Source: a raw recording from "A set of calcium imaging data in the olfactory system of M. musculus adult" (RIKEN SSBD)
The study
The authors use in vivo two-photon GCaMP imaging in adult mice to compare activity during nasal airflow and during odors, in sensory neuron cell bodies, their axon terminals in olfactory bulb glomeruli, and mitral/tufted cells.

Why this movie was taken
It is one of a series of repeated trials at several airflow rates (50, 200 and 300 among those listed, probably mL/min). This is rate 300, field anterior1, trial 4, of mitral/tufted cell dendrites in glomeruli. The GCaMP variant is not recorded. Both panels show the same 509 x 509 µm field, 1.99 µm per pixel. Left: fluorescence (gray, fixed contrast). Right: dF/F against the 0-9 s mean, 4 µm blur; black no change, red +30%, yellow +80%, white +150% or more, blue -25%, cyan -50%. There are 104 frames, 0.429 s apart, 0.0-44.2 s of a 45 s recording, as a 3-frame running mean. Airflow times are not recorded; onset near 13 s is only inferred from sampled trials of the series, and its end is unknown. There is no motion or bleaching correction, and single sniffs cannot be resolved; fast flicker may be aliasing.

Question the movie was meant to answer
Does mitral/tufted dendrite fluorescence change during nasal airflow at this rate, and if so where, when and in which direction?

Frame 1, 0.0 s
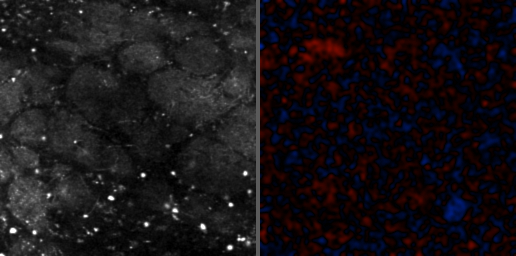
Each rounded, faintly fluorescent territory, from about 40 to 120 µm across, is probably a glomerulus, where the apical dendritic tufts of mitral and tufted cells intermingle. The darker seams between them probably hold unlabelled juxtaglomerular cells and other tissue without GCaMP. In the mouse, sensory neurons expressing one odorant receptor converge on a given glomerulus and release glutamate onto these tufts. Depolarization admits calcium, which brightens GCaMP, while periglomerular and short-axon cells can inhibit the tufts and also restrain the sensory terminals. Other work shows that many sensory neurons respond to air pressure as well as odor, with airflow reported to drive sensory axons in about half of glomeruli and mitral dendrites in more [PMC13116878]. Airflow alone could therefore excite many glomeruli and, through inhibition, suppress others. That is what this trial probes.

For now the system is in its pre-stimulus state, assuming airflow starts near 13 s. Most glomeruli sit close to their own 0-9 s mean, with only fine mottling that is probably detection noise. Two larger patches depart from it by about 10%: one stretch of glomerular neuropil is above its mean and a compact spot in a dim region is below. These probably reflect spontaneous or breathing-linked activity. Resting brightness differs between glomeruli, but expression and depth affect it as much as calcium does.

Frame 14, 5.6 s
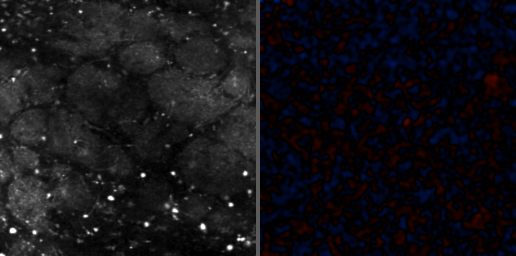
The mitral and tufted dendrites are spontaneously active before the inferred airflow onset, in separate small units rather than across the field. The compact spot noted earlier was about 8% below its mean at 0-0.4 s, rose to a similar height above it by 1.7 s, was raised again at 3.9-5.1 s and is now back near its mean. It is better read as a fluctuating unit, probably a small glomerulus, than as a suppressed one. A small bright glomerulus near the opposite border of the field follows a different course, dipping by 10% at 0.9 s, recovering by 2.1 s and peaking near +8% at 4.7 s. A small glomerulus in a cluster at the other border rises by about 7% at 2.1-3.0 s and again at 4.3 s. The stretch of neuropil raised at 0.0 s falls to its mean, then slightly below by 4.7 s.

A thin, curved process near that cluster is also raised by about 10% at 2.6-4.7 s and back near its mean by 5.6 s. It could be a single dendrite with a brief calcium rise, although a small focus shift could mimic this. The different timings favor local synaptic drive or intrinsic bursting over a shared breathing signal, but aliasing limits that inference.

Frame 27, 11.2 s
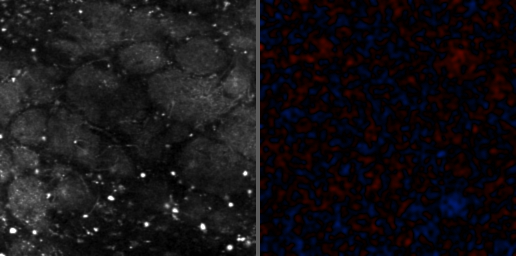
The tufts are still in spontaneous, pre-airflow activity (if onset is near 13 s), and whole glomeruli fluctuate independently of their neighbours. The small bright glomerulus near the border falls from above its mean at 5.6 s to about 9% below it at 8.2-8.6 s, then is slightly raised by 10.3-11.2 s. The larger round glomerulus beside it is modestly above its mean at 8.6 s, below at 10.3 s and above again at 11.2 s. The small glomerulus in the cluster at the opposite border sits about 5% low from 6 to 8.6 s. In the dim region, the compact unit seen fluctuating earlier is now the one below its mean, by about 6% at 10.3-11.2 s, while a different unit nearer the corner is raised by about 5% at 9.4-10.3 s.

Opposite signs in neighbours argue against a field-wide brightness change. Lateral inhibition could contribute, but the first pair is opposed at 8.6 s and raised together at 11.2 s, so separate sensory or intrinsic drive is at least as likely. Aliased breathing is also possible. These swings, no more than about 10% when averaged over a glomerulus, set the baseline that any airflow response must exceed.

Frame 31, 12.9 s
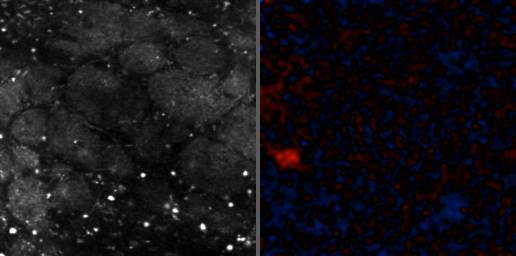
A small glomerulus in the cluster near one edge of the field, about 50 µm across, produces the strongest calcium rise so far. It is barely above its mean at 12.0 s, clear at 12.4 s (about +10%) and about +20% at 12.9 s, where its earlier swings stayed within 7%. The rise fills the unit and stops near its edge, so its tufts are probably being excited together by their shared sensory input and by coupling among sister mitral and tufted cells. Neuropil at the same edge of the field rises more weakly.

The bright glomerulus next to the active one drifts slightly below its mean, and the round glomerulus across the field goes from raised at 11.6 s to modestly below by 12.4 s. Lateral inhibition could explain this, but both changes are within the baseline swings.

The timing fits the inferred airflow onset, since frame averaging can spread a rise about 0.4 s earlier. A spontaneous burst is more likely, however: the same glomerulus shows no such lead in three repeats at this airflow rate, though it makes comparable rises of 15-18% before airflow in them.

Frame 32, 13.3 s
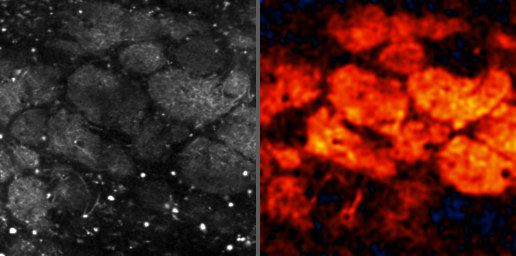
Most glomeruli in the field now receive strong excitation almost together, and calcium rises through their mitral and tufted tufts to about +20-50%. Recruitment on this scale far exceeds the baseline swings and fits airflow onset, probably as pressure-sensitive sensory neurons release glutamate onto many glomeruli. The rises fill individual glomeruli and stop at the seams, while fixed bright spots do not shift, so tissue movement is unlikely.

The 12.9 s average showed almost none of this, so most of the rise must fall in the newest frame, near 13.7 s, and its peak is probably underestimated. Thin processes beside the dim region also brighten, consistent with calcium entering individual dendrites.

A round glomerulus among strongly active neighbours stays near its mean, as does one at the opposite edge; a patch in the dim region remains slightly below. They may lack airflow-sensitive input or be held down by inhibition. The small early glomerulus doubles, to about +40%, and so joins the general response rather than standing apart from it. Its lead could be earlier recruitment or, more likely, a coincidental spontaneous burst.

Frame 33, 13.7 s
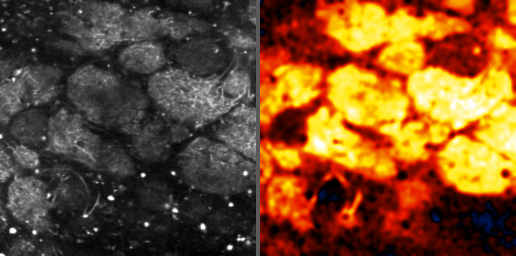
The airflow response keeps building: most mitral and tufted tufts now reach about +80-130%, with small patches near +150% in the large glomerulus that was already among the strongest. Its fine dendritic branches also stand out in the raw fluorescence. Because each average spans three frames, this step requires much higher calcium near 14.1 s than near 12.9 s. Sustained glutamate release, amplified by dendritic coupling and tufted-cell excitation, could drive this, although GCaMP lag also shapes the rise.

The response is graded by glomerulus. The bright glomerulus beside the dim region reaches only about +40-50%. The two low responders are now slightly raised, by roughly 10-15%, but out-of-focus light from active neuropil could contribute. A compact spot in one rises further and may be a dendrite or cell body.

In the dim region, a small glomerulus remains slightly below its mean while thin dendrites at its border brighten. They probably serve other glomeruli; weak input or inhibition could explain its silence.

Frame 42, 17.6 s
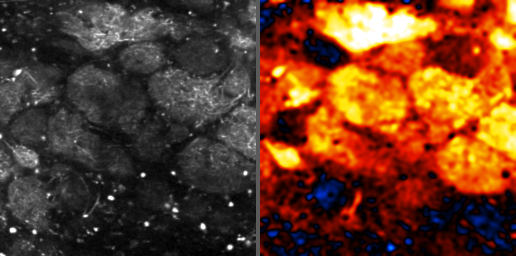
The excitation peaks near 14.6 s, when many tufts reach +150% or more, then declines at glomerulus-specific rates. By 17.6 s most have fallen to about +40-90%, but the large glomerulus at one edge stays near +150% over much of its area. The border glomerulus that rose first is strongest at about 14.6-16.3 s and remains near +110%, while the small bright one at the opposite border has already dropped to about +40%. Such unequal decay argues against bleaching; adaptation of sensory drive and feedback inhibition probably differ between glomeruli. Airflow may also have stopped, with GCaMP decay slowing the fall.

Suppression develops more slowly. The silent small glomerulus in the dim region sinks to about -10%, and about -15% in its core, while the bright glomerulus beside it falls almost to baseline. A patch beside the persistently active glomerulus is briefly raised, to about +40%, then slips a few percent below its mean after 16.7 s. Lateral inhibition could do this, but loss of tonic drive is at least as likely: in odor experiments, suppressed mitral/tufted calcium nearly always came with reduced glutamate input [PMC8059884].

One low responder, the round glomerulus among active neighbours, was in fact briefly excited to about +60-65% before falling by 16.3 s, although scattered light from its neighbours may have contributed.

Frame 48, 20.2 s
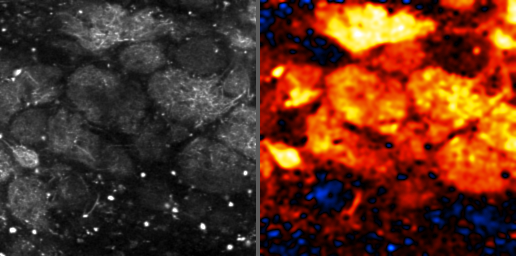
The excitation settles into an undulating plateau, so many mitral and tufted tufts are probably still being driven. The large central glomerulus and the one with the bright branches stop falling, rise slightly at 18.0-18.9 s to about +70% and +90%, then slip to about +50% and +70% by 20.2 s. GCaMP decay alone should not hold such a plateau or produce a rise within it, which weakens my suggestion that airflow had already stopped, though self-sustained dendritic activity remains possible. In repeats at this rate the same small rise appears at nearly the same time in most cases, so it is probably tied to the stimulus.

Decline is still glomerulus-specific. The most active glomerulus falls from about +145% to +105-110%, whereas the early-rising border glomerulus stays near or above +100%. The low responder among active neighbours returns from about +15% to +5% by 19.7 s, while the compact spot inside it stays raised, so that spot probably belongs to a separately driven dendrite or cell.

The patch beside the most active glomerulus moves with its neighbour instead of against it, up by a few percent at 18.4-18.9 s and down again by 19.7 s. Shared drive or scattered light would do this; lateral inhibition from that neighbour would not. The silent glomerulus in the dim region remains low, near -15% in its core.

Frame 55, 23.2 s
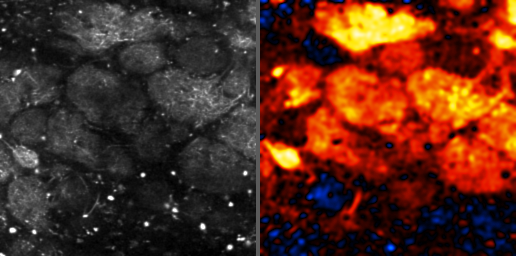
The excited mitral and tufted tufts are still being driven, and their plateau keeps waxing and waning instead of simply declining. The most active glomerulus climbs back from about +105% to +125% at 21.0-21.5 s and then weakens. The large central glomerulus rebounds at 21.5-22.3 s, while the early-rising border glomerulus dips at 20.6-21.5 s and peaks near 22.7 s. By 23.2 s all three are lower than at those peaks.

GCaMP decay cannot produce renewed rises, so excitation is probably being refreshed. The staggered timing argues against a field-wide optical change. In most repeats at this rate the waves in the large glomeruli recur at nearly the same times, so there they probably follow the airflow, perhaps as pulses or breaths sampled too slowly. The border glomerulus keeps no such schedule across repeats, which suits local input or dendritic bursting better.

The patch beside the most active glomerulus stays within about 5% of its mean. It is highest when that glomerulus peaks and slips as it weakens, so it again moves with its neighbour. Scattered light or shared input fits this better than inhibition by that neighbour. The silent glomerulus in the dim region stays near -15% in its core, a steadier suppression.

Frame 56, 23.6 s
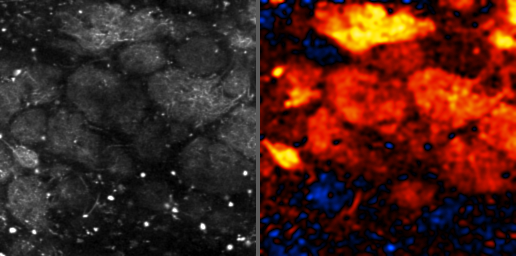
Excitation now weakens in many glomeruli almost together, whereas the earlier waxing and waning was staggered. The glomerulus with the bright branches falls from about +60% to +40%. The large central glomerulus and the round one nearest the dim region slip to roughly +20-30%, and the early-rising border glomerulus drops from about +115% to +85%. Even the most active glomerulus falls, from about +95% to +80%, though it remains among the strongest. Because successive averages share two frames, calcium signal near 24.0 s must be well below that near 22.7 s. Sensory drive has probably dropped, as airflow ending about 10 s after its inferred onset would predict. Three repeats at this rate and one at a lower rate fall at the same time, which favors a scheduled stimulus end over a chance trough or aliased breathing.

A small, dim glomerulus beside the dim region turns upward, from about +14% to +20%, after having declined since its own peak near 14.6 s. The round low responder at the border also begins to rise, to about +10%. They are perhaps released from inhibition, and their opposite course argues against a uniform optical loss. The silent glomerulus stays near -15% in its core, so its suppression has not yet lifted with the excitation.

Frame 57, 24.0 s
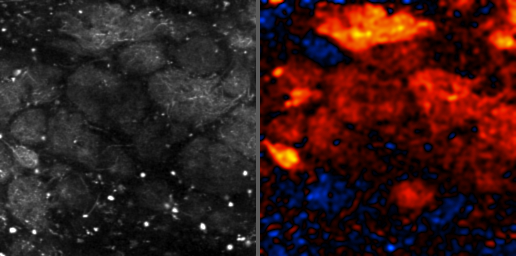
The drop in excitation deepens and includes the most active glomerulus, which falls from about +80% to +50%, so its tufts are losing drive too. The large central glomerulus slips to about +15%, the one with the bright branches to +25%, and the round one nearest the dim region to roughly +10%. Two steps in the same direction fit airflow withdrawal better than the earlier staggered waxing and waning. The early-rising border glomerulus remains near +70%, so decay still differs between units.

Activity meanwhile grows in units that were quiet or fading. The small, dim glomerulus reaches about +20-30% across its whole area, the round border glomerulus nearly +20%, and a unit near the corner of the dim region, about 10% below its mean at 22.7 s, crosses above it. Release from inhibition or delayed input of their own could drive them. Inhibition does not lift everywhere: the silent glomerulus stays low, and the patch beside the most active glomerulus deepens to about -7% as that neighbour weakens. Fading scattered light may simply unmask the patch's deficit; loss of tonic drive or slower inhibition could underlie it.

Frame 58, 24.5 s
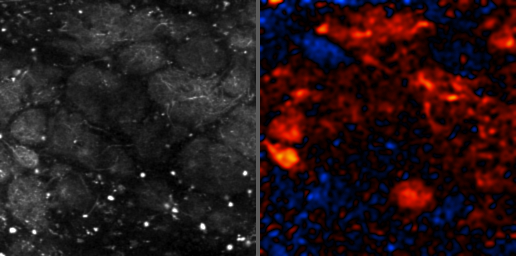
Excitation collapses across most mitral and tufted tufts. In this third consecutive step down, the most active glomerulus falls from about +50% to under +20% in most of its area, the large central one nearly reaches baseline, and the early-rising border glomerulus drops to about +55%. This strengthens the case for airflow withdrawal, with GCaMP decay probably slowing the visible fall.

As diffuse neuropil signal fades, thin dendrites stay raised in the glomerulus with the bright branches and beside the most active one. These may belong to cells still firing, although a slight focus shift could sharpen them.

The low responder among active neighbours now dips a few percent below its mean, while its compact internal spot stays faintly raised. The patch beside the most active glomerulus reaches its deepest so far, about -13%, but the silent glomerulus begins to recover, patchily. Meanwhile the round glomerulus beside the early border one rises to about +25-30%, the small, dim one to about +30%, and the corner unit of the dim region to nearly +10%. None of these responded with a sustained rise during airflow comparable to that of their strongest neighbours. Rebound or release from inhibition could explain their activity now; a uniform optical loss could not.

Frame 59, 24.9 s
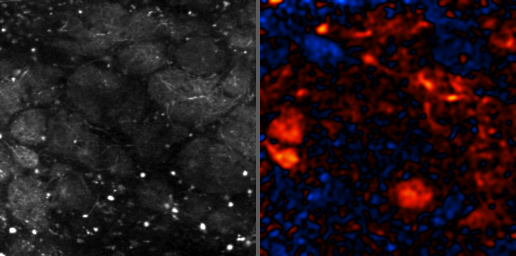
The fall in excitation slows as the broad airflow response clears. The most active glomerulus drops again, to about +10% in most of its neuropil, and the large central glomerulus is within a few percent of baseline. Slower loss near baseline fits calcium clearance and GCaMP decay after drive has stopped, though residual input could contribute.

With that neuropil quiet, two compact spots stand out, and both have brightened since 23.6 s. The one in the seam below the most active glomerulus goes from about +15% to +37%, and a thin process runs from it toward the glomerulus with the bright branches; the other, at that glomerulus's margin, goes from about +35% to +60%. They could be tufted or other juxtaglomerular cell bodies, the first with its dendrite, excited as airflow ends. Juxtaglomerular cells signalling odor offset are known [PMC3578271], but 4 µm blur prevents identification.

The round glomerulus beside the early border one fills in further, to about +30-35%, while that neighbour slips to about +45%; the small, dim glomerulus also rises slightly and the corner unit of the dim region exceeds +10%. These delayed rises look like off responses, probably rebound or disinhibition, and the same units rise at this moment in three repeats. The patch beside the most active glomerulus and the low responder remain below their means.

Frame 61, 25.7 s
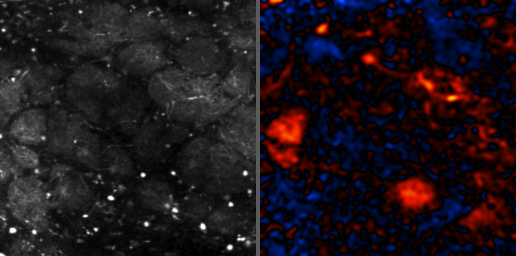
The broad airflow excitation has now almost cleared, leaving activity in a few glomeruli and individual dendrites. The most active glomerulus falls from about +10% to near baseline in most of its neuropil. The glomerulus just inward of the round one dips about 3% below baseline, perhaps an after-inhibition, though the change is barely above noise.

The two glomeruli at the border separate further: the early-rising one decays to about +20-25%, while the round one holds near +35-40%. The small, dim glomerulus also holds near +30-35%, and the corner unit of the dim region reaches about +15%. Signal sustained this long after the general fall is unlikely to be GCaMP decay alone, which supports delayed drive or disinhibition.

The compact spot in the seam and its thin process stay raised while surrounding neuropil quiets, as do the bright branches it runs toward, consistent with continued firing in one cell or a few. The suppressed patch beside the most active glomerulus is unchanged, near -12%, so its inhibition or loss of drive outlasts the excitation.

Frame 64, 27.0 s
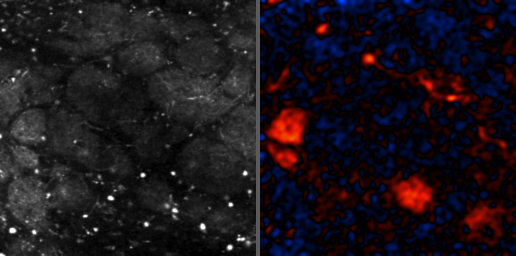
The mitral and tufted network is settling after the broad response, while a few glomeruli stay independently active. The round border glomerulus holds near +35-40%, its early-rising neighbour near +20-25%, the small, dim glomerulus near +30% and the corner unit of the dim region near +15%. The early-rising one has therefore stopped falling, which suggests that its tufts still receive drive or sustain their own activity, not just slow GCaMP decay.

Elsewhere residual signal fades. The bright branches slip from roughly +50-60% to +35-45% and the thin process toward them dims, but the compact seam spot stays near +40-45%, as expected if calcium clears faster from a thin dendrite than from a cell body. Diffuse neuropil farther along that side also quiets, exposing another thin dendrite.

Suppression eases locally: the silent glomerulus moves just above its mean, and the patch beside the formerly most active glomerulus recovers partway, to about -8%. Several formerly excited glomeruli sit 3-5% below their means, possibly after-inhibition, though bleaching or slight focus drift could produce the same. The large central glomerulus is at its mean.

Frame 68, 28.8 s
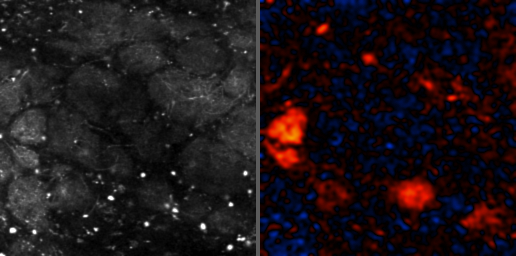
The two neighbouring border glomeruli are becoming more active again, several seconds after the broad response collapsed. The round one climbs gradually from about +33% to +45%, and its early-rising neighbour recovers to about +35%. GCaMP decay cannot produce these rises, so calcium entry has been renewed, by sensory input, disinhibition or self-sustained tuft activity. The seam between them stays near baseline, suggesting two separately excited tufts. Their histories differ: the round one stayed within about 3% of its mean before airflow, and it rises after the collapse in every repeat examined, so a true off response is more likely than chance there. The early-rising one fluctuated before airflow, and its late rises fall at different times in the repeats, so spontaneous bursting is more likely.

The small, dim glomerulus holds near +30%. The formerly silent, suppressed glomerulus between it and the border pair becomes weakly raised, by about 5-10%, from 27.9 s onward, as it also does in the repeats. Meanwhile the compact seam spot slips to about +30-35%, its process nearly disappears and the bright branches fade, so firing there is probably subsiding. The faint dips in the upper central glomeruli ease, which fits waning after-inhibition better than progressive bleaching, though a small focus change remains possible.

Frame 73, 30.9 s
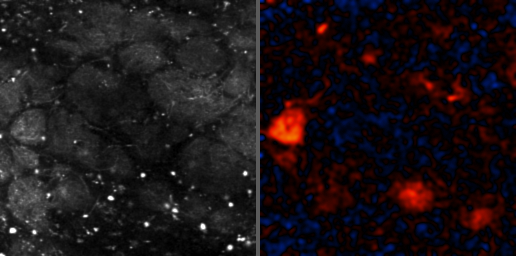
The two border glomeruli part ways again, which supports separate control of their tufts. The early-rising one peaks near +45% around 29.6 s, then falls to about +10-15% by 30.9 s, while its round neighbour stays near +40%. A fall this quick after several seconds of raised signal suggests that calcium entry stopped rather than slowly waned, with GCaMP decay following. It therefore looks more like the end of a spontaneous burst than a lingering airflow response, although sensory input or inhibition could also have ended it.

From about 29.6 s, a thin process brightens by about 10% at the upper margin of the round glomerulus and extends obliquely away. It is probably a dendrite sharing that tuft's drive, although a slight focus shift could reveal it. In the dim region, the corner unit that has been active since about 24.5 s dips near 29.2 s and recovers to about +15-20%, so it is probably a small glomerulus with its own sustained off response rather than a new burst. The small, dim glomerulus begins to ease, from about +30% to +25%.

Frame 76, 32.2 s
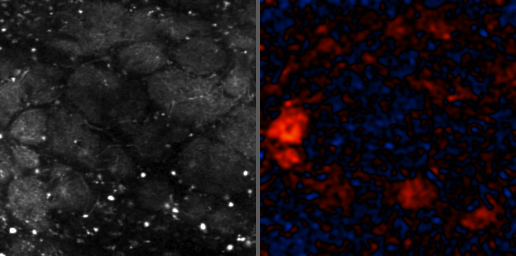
The early-rising border glomerulus bursts again. Its tuft signal climbs from about +12% at 30.9 s to +22% by 32.2 s, so calcium entry had only paused. Such repeated rises and falls resemble its pre-airflow fluctuations in form but are larger, since those stayed within about 7% until 12 s. Intermittent bursting or sensory drive fits, although slowly sampled breathing could look similar. The round neighbour eases from about +40% to +33%, and the seam between them stays quiet, so the renewed rise belongs to the small unit's own tuft rather than to spillover light.

Elsewhere, late activity subsides. The small, dim glomerulus falls from about +25% to +13%, and the bright branches nearly fade, probably as firing there declines. The compact spot at the margin of the formerly most active glomerulus also fades, while weak, diffuse rises of about 5-10% appear in nearby neuropil, including the patch that was suppressed after airflow. These could be low-level spontaneous input or a mild rebound. The large central glomeruli are within about 2% of their means, so no lasting after-inhibition is evident there.

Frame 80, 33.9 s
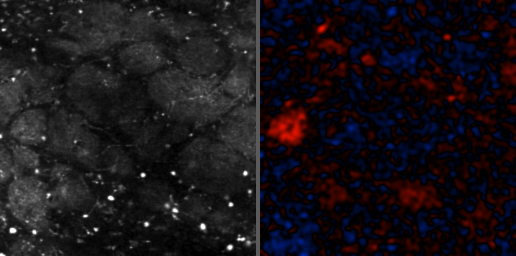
The early-rising border glomerulus ends its second burst: its tuft signal holds near +20% through 33.0 s, then drops to baseline by 33.9 s. As before, the fall is quick and confined to this unit, so calcium entry into its tuft probably stopped, followed by GCaMP decay. Intermittent bursting or sensory drive fits, as could aliased breathing. Its round neighbour also eases, from about +33% to +22%, but more gradually and without reaching baseline, and it still fills its own territory, so its tufts probably retain separate drive.

Late activity is subsiding elsewhere too. The corner unit of the dim region fades to a faint patch of about +5%, and the small, dim glomerulus weakens to about +10%. The compact spot at the margin of the formerly most active glomerulus brightens again to about +25% after its brief fade, so a single cell or dendrite there is probably firing intermittently. The corner of the dim region on the border pair's side dips slightly, to about -7%; weak inhibition, bleaching or focus drift could explain this.

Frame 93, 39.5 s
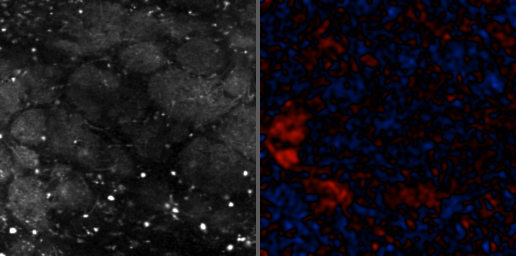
Spontaneous-looking activity continues in the same few glomeruli, with no return of the broad airflow response. The early-rising border glomerulus starts a third burst: its tufts stay near baseline until about 35.6 s, rise weakly to +5-10% from 36.5 s, then step up to about +20% at 39.5 s. Its round neighbour eases to about +15%, and the seam between them stays comparatively quiet, again suggesting separate control.

The formerly silent glomerulus between this pair and the small, dim one loses its weak signal around 35.6-36.5 s, then rises again by 39.5 s, to about +15-20% along one curved side, as if only some of its dendrites are driven. The small, dim glomerulus fades by 37.8-38.6 s and partly recovers. Across the field, the small bright glomerulus that fluctuated before airflow dips by about 8% from 38.6 s. Intermittent sensory input or tuft bursting probably underlies these cycles, though aliased breathing remains possible.

The bright glomerulus beside the dim region dips by about 5% from 37.3 s. The border glomerulus's weak rise slightly precedes this and its sharper step follows it, so timing alone neither supports nor excludes lateral inhibition.

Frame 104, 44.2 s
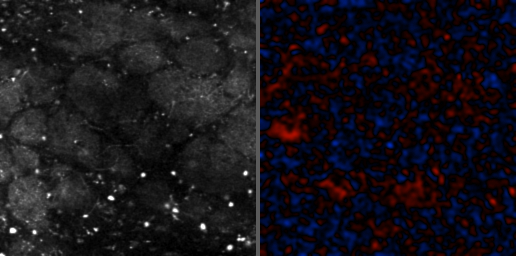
The early-rising border glomerulus ends its third burst: its tufts fall from about +20% to +7% by 40.3 s and reach baseline by 40.8 s, so calcium entry probably stopped abruptly again. The round neighbour does the opposite, strengthening from about +12% to +20% by 41.6-42.5 s. It then eases, with signal concentrated in one half by 44.2 s, as if only some of its dendrites remain driven. Separate intermittent input or tuft bursting fits, though reciprocal inhibition or aliased breathing is possible.

Across the field, the small bright glomerulus dips to about -12% at 40.3-40.8 s and recovers partway, much as it did before airflow. The formerly silent glomerulus fills in to about +10% at 41.2 s, then retreats to its curved side, while the small, dim glomerulus stays weakly active.

The broad excitation never returns. Most tufts end within about 2% of their pre-airflow mean, arguing against severe bleaching or drift. Overall, this trial supports widespread, glomerulus-specific excitation during probable airflow (about 13-24 s), with sparse suppression, delayed activity in a few units as the excitation ends, and local bursting later. The airflow timing remains inferred.

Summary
Mitral and tufted cells send their apical dendritic tufts into glomeruli, where sensory neurons excite them with glutamate and local interneurons can inhibit them. The resulting calcium entry brightens GCaMP. Before about 12 s, a few glomeruli fluctuated independently, by about 10% or less. One small border glomerulus rose to about +20% at 12.4-12.9 s, then most rose together at 13.3-13.7 s. Many reached +150% or more near 14.6 s, then declined unevenly to a waxing and waning plateau until about 23 s. A few units responded little or sank below their mean, the lowest to about -15% in its core. Excitation collapsed at 23.6-25.7 s, as expected if sensory drive was withdrawn, with GCaMP decay slowing the visible fall. As it fell, a different set became active: the round border glomerulus that had barely responded, a corner unit that had been slightly suppressed, two compact spots, a small, dim glomerulus for a second time, and later the silent, suppressed glomerulus. Most tufts ended near their starting level.

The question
Fluorescence changes strongly, mainly upward, in most glomeruli from about 13 to 24 s. Its extent, sharp glomerular borders, stable tissue position and return to baseline make movement or bleaching unlikely explanations. Decreases are fewer and smaller: about -10% (core -15%) in a dim-region glomerulus during the response, and about -13% in a patch beside the most active glomerulus, deepest just after it. Airflow times are not recorded, but three repeats at this rate and one at 200 rise and collapse at the same times, which makes attribution to the scheduled stimulus likely. In the single trial at rate 50 examined, the main glomeruli peak similarly but have no sustained plateau, so the plateau probably depends on rate. Sniff-locked activity cannot be resolved, and sensory input cannot be separated from local circuit effects.

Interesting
1. Weak or suppressed responders become active as excitation ends. The round border glomerulus goes from about +5% on the plateau to +30-45%, and the corner unit from about -7% to +15-20%; the silent glomerulus turns weakly positive later. All three do so in the three repeats, so chance is unlikely. Disinhibition, rebound or offset-driven input remain open. Test: vary airflow duration with recorded offset, and block GABA receptors locally.

2. Suppression need not mean inhibition. The patch beside the most active glomerulus rises and falls with it on the plateau and is lowest once that glomerulus is quiet, in this trial and the repeats. In odor work, suppressed mitral/tufted calcium usually accompanies reduced glutamate [PMC8059884]. Moderately sure of the timing, unsure of the mechanism; scattered light may hide earlier suppression. Test: image glutamate and sensory terminals simultaneously.

3. The early-rising border glomerulus bursts repeatedly, peaking near 29.6, 32-33 and 39.5 s, on a different course from its neighbour. Its late bursts fall at different times in repeats, whereas the plateau waves of the large glomeruli recur at nearly the same times in most. This suggests local bursting in one and stimulus-linked or aliased rhythm in the others. Test: faster imaging with respiration and airflow recording, then naris occlusion or glutamate receptor block.

